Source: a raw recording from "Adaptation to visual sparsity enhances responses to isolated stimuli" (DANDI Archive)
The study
The authors image genetically targeted optic-lobe neurons in living, head-fixed flies viewing light and dark patterns. They ask how cells of the ON (brightening) and OFF (darkening) pathways adapt to stimulus sparsity, that is, whether contrast changes are rare and isolated or dense.

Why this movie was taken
It is one of many recordings, covering several cell types and flies, collected to compare responses across stimuli; it was not chosen for what it shows. Mi1 neurons (ON-pathway medulla cells) express GCaMP6f (brighter = more calcium) in a female, 2-7 days old (UASGC6f; R19F01). Top: fluorescence in one optical plane. Bottom: difference from each pixel's median over the clip (grey none, white brighter, black dimmer), so grey is not a pre-stimulus baseline. The clip is one minute, from 5.5 min into an 8-min recording; 195 frames, each averaging 4 raw frames, about 0.31 s apart if the stated 13 frames/s is right (the file also carries 3). Background subtracted, smoothed; bleaching not corrected. Stimulus identity and times, scale and orientation are not recorded. Speckle is photon noise; paired black and white edges may be motion; faint stripes may be stray stimulus light.

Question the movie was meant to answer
Does Mi1 calcium change during visual stimulation, and if so where, when and in which direction?

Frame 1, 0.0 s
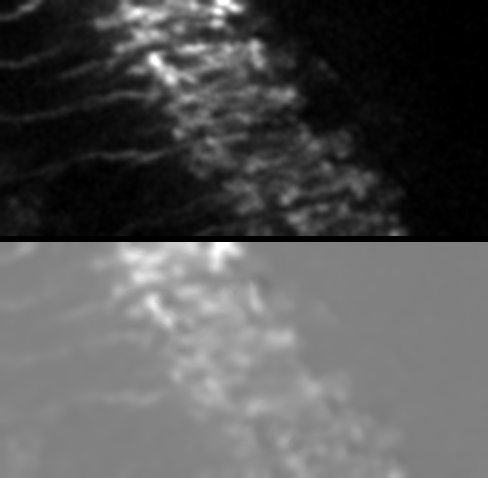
Mi1 neurons repeat across the medulla, about one per visual column, so neighbouring cells sample neighbouring points in the fly's view. From other work, L1 lamina neurons release glutamate that inhibits Mi1 (PMC6079023). Brightening reduces this release, so Mi1 depolarizes, with GABA circuits also contributing (PMC6845231); calcium enters, and Mi1 probably excites T4 motion detectors through acetylcholine (PMC5435463). Mi1 mainly uses graded voltage, and GCaMP6f reports the resulting calcium with a lag. The experiment asks whether these responses change when contrast events are sparse or dense.

Here the Mi1 neurites run roughly parallel, as expected of columnar cells, and enter an oblique band of dense, beaded arbors from one side only. The band ends at a smooth border with no neurites leaving beyond it and no clear cell bodies. That fits the deepest terminals, in layers M9-M10 where Mi1 contacts T4, better than the outer layers, which should have Mi1 processes on both sides; with one plane and no recorded orientation this stays probable.

Mi1 calcium is probably elevated now: the whole band is about 1.4-1.7 times its clip median, and several thin neurites are raised too. The arbors at one end stand out mainly because they carry more fluorescence, since their proportional gain is similar to the rest. Such breadth suggests many columns are active together, perhaps after brightening, but uncorrected bleaching would also favour an early frame.

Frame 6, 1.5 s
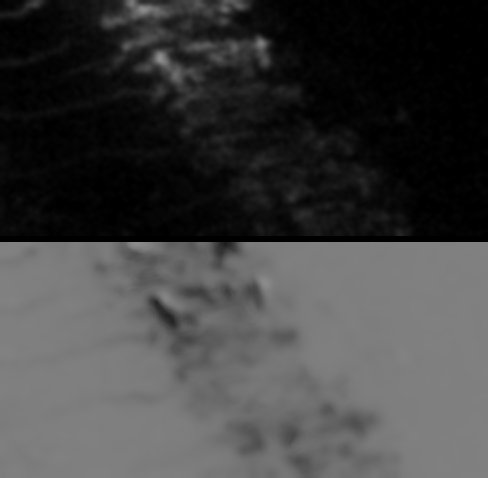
Mi1 calcium falls across the whole imaged band within about a second, probably as the cells repolarize and calcium is pumped out of their arbors. The fall is not uniform. Columns at the end with fainter arbors first gain calcium, peaking near 0.3 s at almost twice their clip median, while the middle of the band dips slightly. Most of the decline comes after 0.6 s, when calcium drops by about a third per frame (0.3 s): by 0.9 s only columns at the brighter end are still slightly above median, and by 1.5 s nearly all arbors and several neurites are at about half of it. The staggered start suggests local inputs reaching different columns, and the common fall a shared loss of excitation. Darkening, which increases L1's inhibitory glutamate release, or decay after a brief brightening could both cause this.

This speed makes bleaching, raised earlier, an unlikely main cause. The tissue also shifts slightly, so the paired edges on the brightest varicosities are partly motion, but the arbors stay recognizable while dimming. Calcium is still falling at 1.5 s, so the cells have not yet reached rest.

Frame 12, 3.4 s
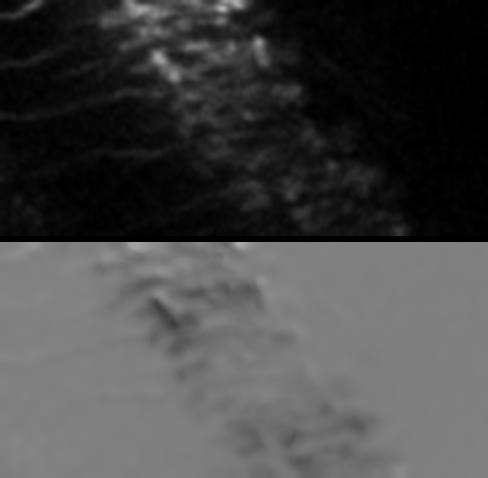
Mi1 calcium drains for another second and then rebounds abruptly. Arbors across the band reach their low near 2.5 s, at about 0.3 of the clip median, and within one frame (0.3 s) calcium climbs again in all columns. The fainter end gains most at first, more than doubling by 2.8 s, and peaks by 3.1 s; the middle and brighter end rise by about half at 2.8 s and continue to 3.1-3.4 s. By 3.4 s the first responders are already losing calcium while the brighter end holds its gain. Neurites brighten too, suggesting depolarization along the cells and not only at arbor synapses.

Brightening that relieves L1's inhibition would produce this rise. The shared start with unequal growth is what bright patches or an edge crossing neighbouring columns could give, though the stimulus is unknown. Slow decline and fast rise fit calcium clearance versus entry, with GCaMP6f's slower decay adding to the difference. The rise cannot be bleaching, and the arbors barely move. Most only return towards their median, so this is a partial recovery.

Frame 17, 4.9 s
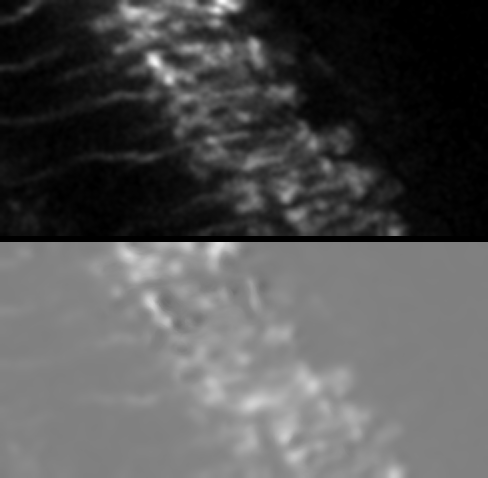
Mi1 calcium rises again, more strongly, and the rise travels along the row of columns. Arbors at the fainter end gain calcium first, at 3.7 s, while the rest of the band is still below its median. The middle follows by 4.0 s and the brighter end by 4.3 s, peaking near 4.6 s as the first responders decline. By 4.9 s the brighter end is falling and the fainter end is slightly up again, perhaps the start of another response.

This repeats the order of the last rebound but carries most of the band above median. Because Mi1 columns map visual space, a bright edge or patches lighting in sequence could relieve L1's inhibition column by column; a uniform flash fits less well. Neurites joining the middle arbors brighten with them, so the signal probably spreads within each cell. The brighter end dips further at 4.0 s, just before its rise: perhaps continued decay, or surround inhibition from neighbouring columns. Slight movement adds paired edges but cannot explain this sequence.

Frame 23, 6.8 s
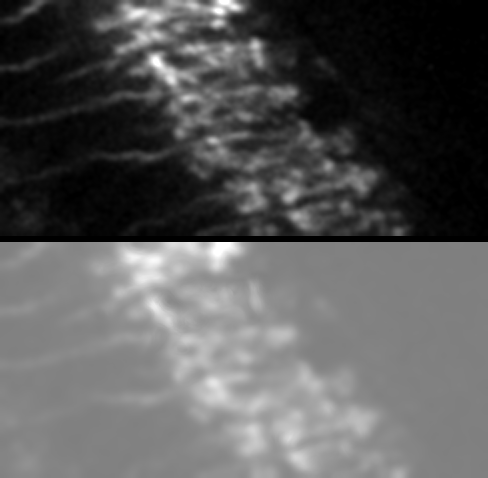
Mi1 calcium now pulses about once a second, and each pulse starts before the previous one has cleared. The response beginning at 4.9 s matures at the fainter end by 5.2 s and in the middle by 5.5 s, with only a modest gain at the brighter end. After a partial fall at 5.8 s, the fainter end rises again, more strongly, at 6.2 s; the middle and brighter end peak at 6.5 s as it declines. By 6.8 s most arbors are falling but remain above median.

The same order in four rises now suggests a repeating stimulus, such as bright bars or a grating crossing the columns, though regular patches could look alike. Closely spaced excitation probably lets calcium accumulate, and GCaMP6f's slow decay would exaggerate this. Neurites also stay raised, more than at 4.9 s, so the elevation extends along the cells. No weakening that would suggest adaptation is visible across these pulses.

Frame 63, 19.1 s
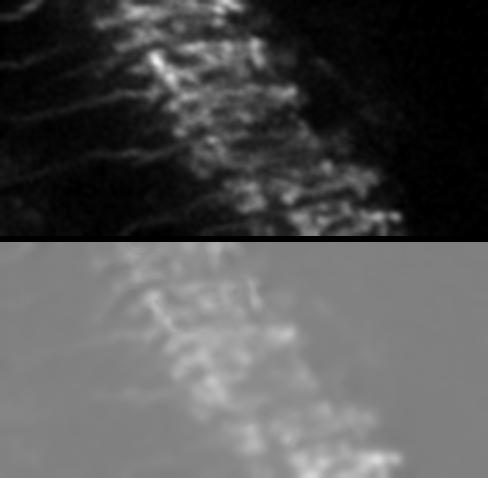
Mi1 cells lose their excitation, are driven together for about five seconds, lose it again, then respond in separate groups. The pulsing response fades between 7.7 and 8.3 s in all columns, leaving the band at about 0.4 of its median by 9.5 s. Recovery starts at 9.8 s in the fainter end, and by 10.8 s every column is raised. Calcium then stays at roughly 1.6-2.1 times median, neurites included, and peaks at 14.8 s. So no weakening appears during five seconds of drive, although contrast steps too brief for GCaMP6f to resolve could be blended here.

A second collapse begins at 15.4 s. By 16.6 s the fainter half is near half its median while the brighter end is still close to it; the paired edges there are slight movement. A loss of bright input, or darkening, would explain both collapses.

At 17.2 s the brighter end and adjoining middle columns rise with their neurites while the fainter end stays low. By 18.2 s the fainter end is up and the brighter end has dropped. Such regional independence supports local, column-by-column drive. This order reverses the earlier one, which weakens my idea of one pattern repeatedly moving the same way; changing direction or shuffled patches both fit. By 19.1 s most arbors are raised, the extreme fainter end most.

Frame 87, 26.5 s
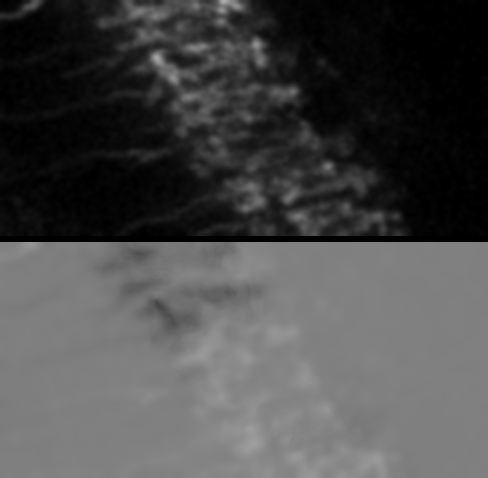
Mi1 calcium now comes in brief, mostly regional rises separated by deep losses. Arbors and neurites that were raised at 19.1 s have fallen below half their median by 20.6 s. At 21.2-21.5 s the extreme fainter end rises strongly, with the columns beside it near median at 21.5 s; by 21.8 s the fainter half and part of the middle are raised, and by 22.2 s the middle holds its gain as the fainter end falls. The brighter end never clearly exceeds its median. Such shifting boundaries support local columnar drive, perhaps with bright input confined to a few points in the fly's view.

The whole band then drains to about a quarter of its median at 23.7 s, with neurites barely visible, so the 20.6 s level was not rest. Sustained darkness, or too little bright input, would let calcium clear this far. The brighter end falls most in absolute terms, partly because it has more fluorescence to lose.

Two separate recoveries follow. The first, led by the extreme fainter end, lifts the band only to about 0.7 of median at 24.9 s and is lost by 25.8 s. The second more than doubles calcium within one frame and nearly evenly: at 26.5 s the fainter end and middle are just above median and the brighter end slightly below. The same arbors return, arguing against bleaching or lasting focus loss. Without stimulus times, these weaker rebounds cannot be called adaptation.

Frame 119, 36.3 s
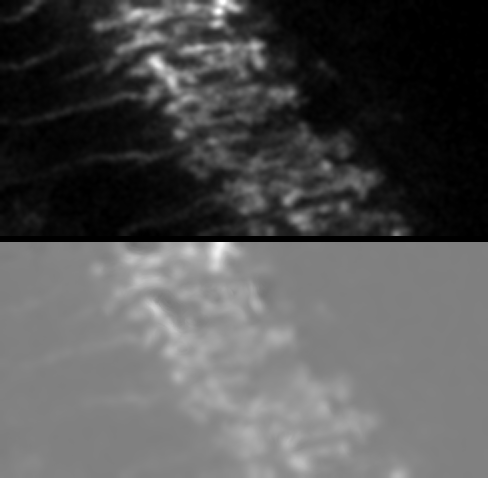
Mi1 cells pass from brief, fading responses to near-complete loss of their calcium signal, then to a renewed strong drive of the whole band. The rise seen at 26.5 s peaks one frame later, just above median, and has fallen below half by 27.4 s. Smaller rises follow at 28.0 s, mainly in the extreme fainter end, and at 28.9-29.2 s. Each is short, as expected if bright events are now rare for these columns. Calcium then drains everywhere to about a fifth of its median by 30.8 s, with neurites almost gone. Darkness or lack of bright input would let it clear this far, so the clip median probably reflects substantial ongoing drive.

Recovery begins by 31.4 s, with the fainter end ahead. At 32.0 s most columns are near or above median while parts of the brighter end lag, and by 32.9 s the whole band and several neurites are strongly raised, at about 1.7 times median. So the weak rebound at 26.5 s was not a lasting loss of responsiveness.

Calcium then fluctuates between about 1.3 and 1.7 times median, dipping at 34.5 and 35.4 s and returning at 34.8-35.1 s and 36.0 s as high as the first peak, before dropping again by 36.3 s. These repeated full returns speak against adaptation during this drive; changing input is the simpler reading of the dips. Paired edges at the brighter end indicate slight movement, too local to explain the band-wide changes.

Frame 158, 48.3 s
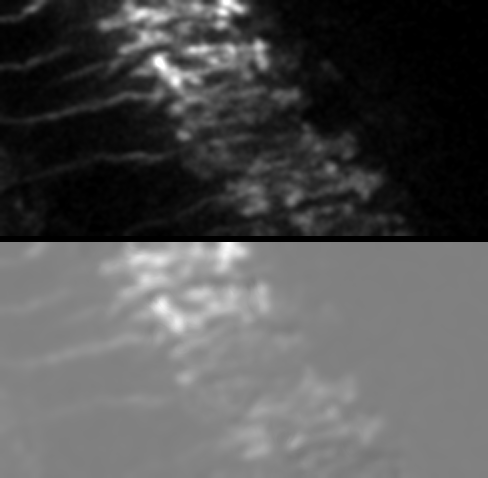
Mi1 cells lose calcium, are driven across the band for about five seconds, lose it again, and then respond most strongly at the brighter end. After 36.3 s all columns decline together, to below 0.4 of median by 37.8 s. A new response starts at 38.5 s; at 38.8 s the fainter half is well above median while the brighter end is still below it, and by 39.1 s both are raised. Calcium then builds to about 1.6 times median, neurites included, with different columns leading from moment to moment. It is as high at 43.1-43.4 s as earlier in this response, so sustained drive again brings no visible weakening.

The next collapse begins after 43.4 s. At 43.7 s the middle is back near median while the brighter end and a group toward the fainter end stay raised; by 44.9 s the whole band is near half its median. Darkening or lost bright input fits, with slight movement producing some of the paired edges.

Recovery at 45.5-45.8 s is nearly even along the band. From 46.5 to 48.3 s the brighter end and its neurites stay at about 1.5 times median while the middle is only modestly raised and the extreme fainter end near median. One edge sweeping the row would not produce this; separate bright patches probably would. Middle cells responded strongly five seconds earlier, so they are probably receiving less excitation now, though local adaptation remains possible.

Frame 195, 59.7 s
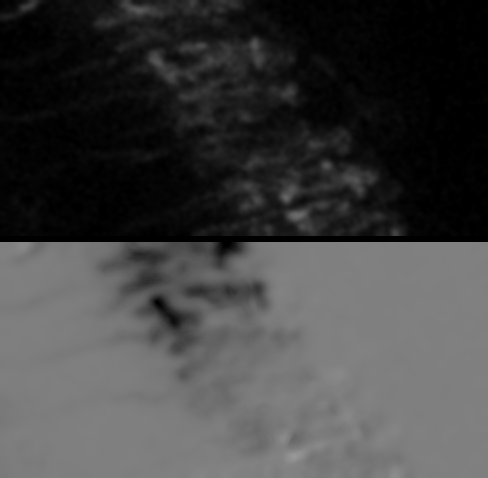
Mi1 cells keep their strong response for two more seconds, lose it, give only weak and patchy rises for five seconds, then empty of calcium before the fainter end restarts. The fainter end rejoins at 49.5-50.2 s, so the band is again about 1.6 times median before all columns fall after 50.5 s. By 52.3 s most are at 0.3-0.6 of median, but one group within the brighter end has cleared more slowly, to about 0.7.

From 52.6 s the brighter end recovers first and only just passes its median, that same group most clearly, while the rest stay below. All columns are low at 54.8 s, and small rises at 55.1 and 56.0-56.3 s, fairly even along the band, do not reach median overall. At 57.2 s the group is again slightly raised, by 10-20%, with its neighbours near or below median. This favours local bright input relieving L1's inhibition in a few columns, but the difference is small and slight movement could add to it. Weak rises so soon after a strong response could mean rarer bright events or reduced responsiveness.

The whole band then falls together, by about a third per frame at first, the same rate as after 0.6 s. That fits calcium clearance and GCaMP6f decay after excitation ends and does not require stronger inhibition. Arbors and neurites are lowest at 59.1 s, at about a quarter of median. At 59.7 s the fainter end is back near median while the brighter end remains low. Recovery argues against bleaching, but without stimulus times, adaptation remains untestable here.

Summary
Mi1 neurons carry the brightening signal from L1 to T4 motion detectors, about one Mi1 per visual column. From other work, brightening relieves L1's glutamatergic inhibition, with GABA circuits contributing (PMC6845231), so Mi1 depolarizes and calcium enters; GCaMP6f reports this with a lag. The band, entered by neurites from one side and ending at a smooth border, is probably the M9-M10 terminals.

Mi1 calcium repeatedly rose and cleared on a regular cycle. Episodes begin about every 7.1 s (near 3, 10, 17, 24, 31, 38.5, 45.5, 52.5 and 59.5 s), and each complete one lasts about 5 s before a shared decay of about 2 s. In five (about 3-8, 10-15, 31-36, 38-43 and 45-50 s), arbors spent most of the time raised, after a stepwise build-up in the first. In three (about 17-22, 24-29 and 52-57 s), brief, often regional rises were separated by losses. Trials with frequent or rare brightening would produce these two patterns, so the weak rebounds at 24-29 s probably reflect sparse drive. Calcium emptied most at 23.7, 30.8 and 59.1 s. The same arbors recovered after each, though only the fainter end had done so by the last frame.

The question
Partly answered. Mi1 calcium clearly changes, in both directions: the band rises to about twice its clip median and falls to a fifth of it. Changes are largest in absolute terms in the arbor band, but the dimmer neurites change at least as much in proportion. Band-wide gains appear at 10.8-15.1, 32.9-36.0, 39.7-43.4 and 49.8-50.5 s; losses at 2.5, 9.5, 23.7, 30.8, 37.8 and 59.1 s. Regional gains appear at 17.2, 21.5 and, weakly, 57.2 s. Repeated recovery rules out bleaching as the main cause, and slight movement mainly explains paired edges.

Without stimulus times, the movie cannot prove that light caused any change, assign rises to brightening, or measure adaptation. No sustained episode shows a steady run-down of calcium, but other work describes Mi1 contrast adaptation as almost instantaneous (PMC8967382), which frames 0.3 s apart and GCaMP6f's slow decay would hide. All durations also depend on the uncertain frame rate, although the fast shared decays are more plausible at 13 frames/s than at 3.

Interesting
1. Mi1 activity alternates between sustained and fragmented episodes on a shared cycle of about 7 s. Two other Mi1 recordings and one Tm1 recording from this dataset lack this cycle, so it is probably imposed by the stimulus rather than intrinsic to Mi1. Dense and sparse trials with dark intervals would fit; I am confident of the rhythm, less of its cause. Aligning responses to stimulus logs would test it, and comparing isolated responses across trial types would test adaptation.

2. Columns at the fainter end often lead an episode (2.8, 9.8, 24.3, 31.4, 38.8 and 59.7 s). The stimulus layout could cause this, or these columns could recover faster. The brighter end led at 17.2 and 52.6 s and the start was even at 45.5 s, so I favour layout. Full-field flashes and receptive-field mapping would separate these.

3. Groups of columns respond while neighbours stay near or below median (17.2 and 21.5 s; more weakly 57.2 s), and the brighter end dipped before rising at 4.0 s. Local light is the simplest cause; surround inhibition may sharpen the boundary, which is a guess. Single-column spots and annuli, with candidate inhibitory neurons silenced, would test it.

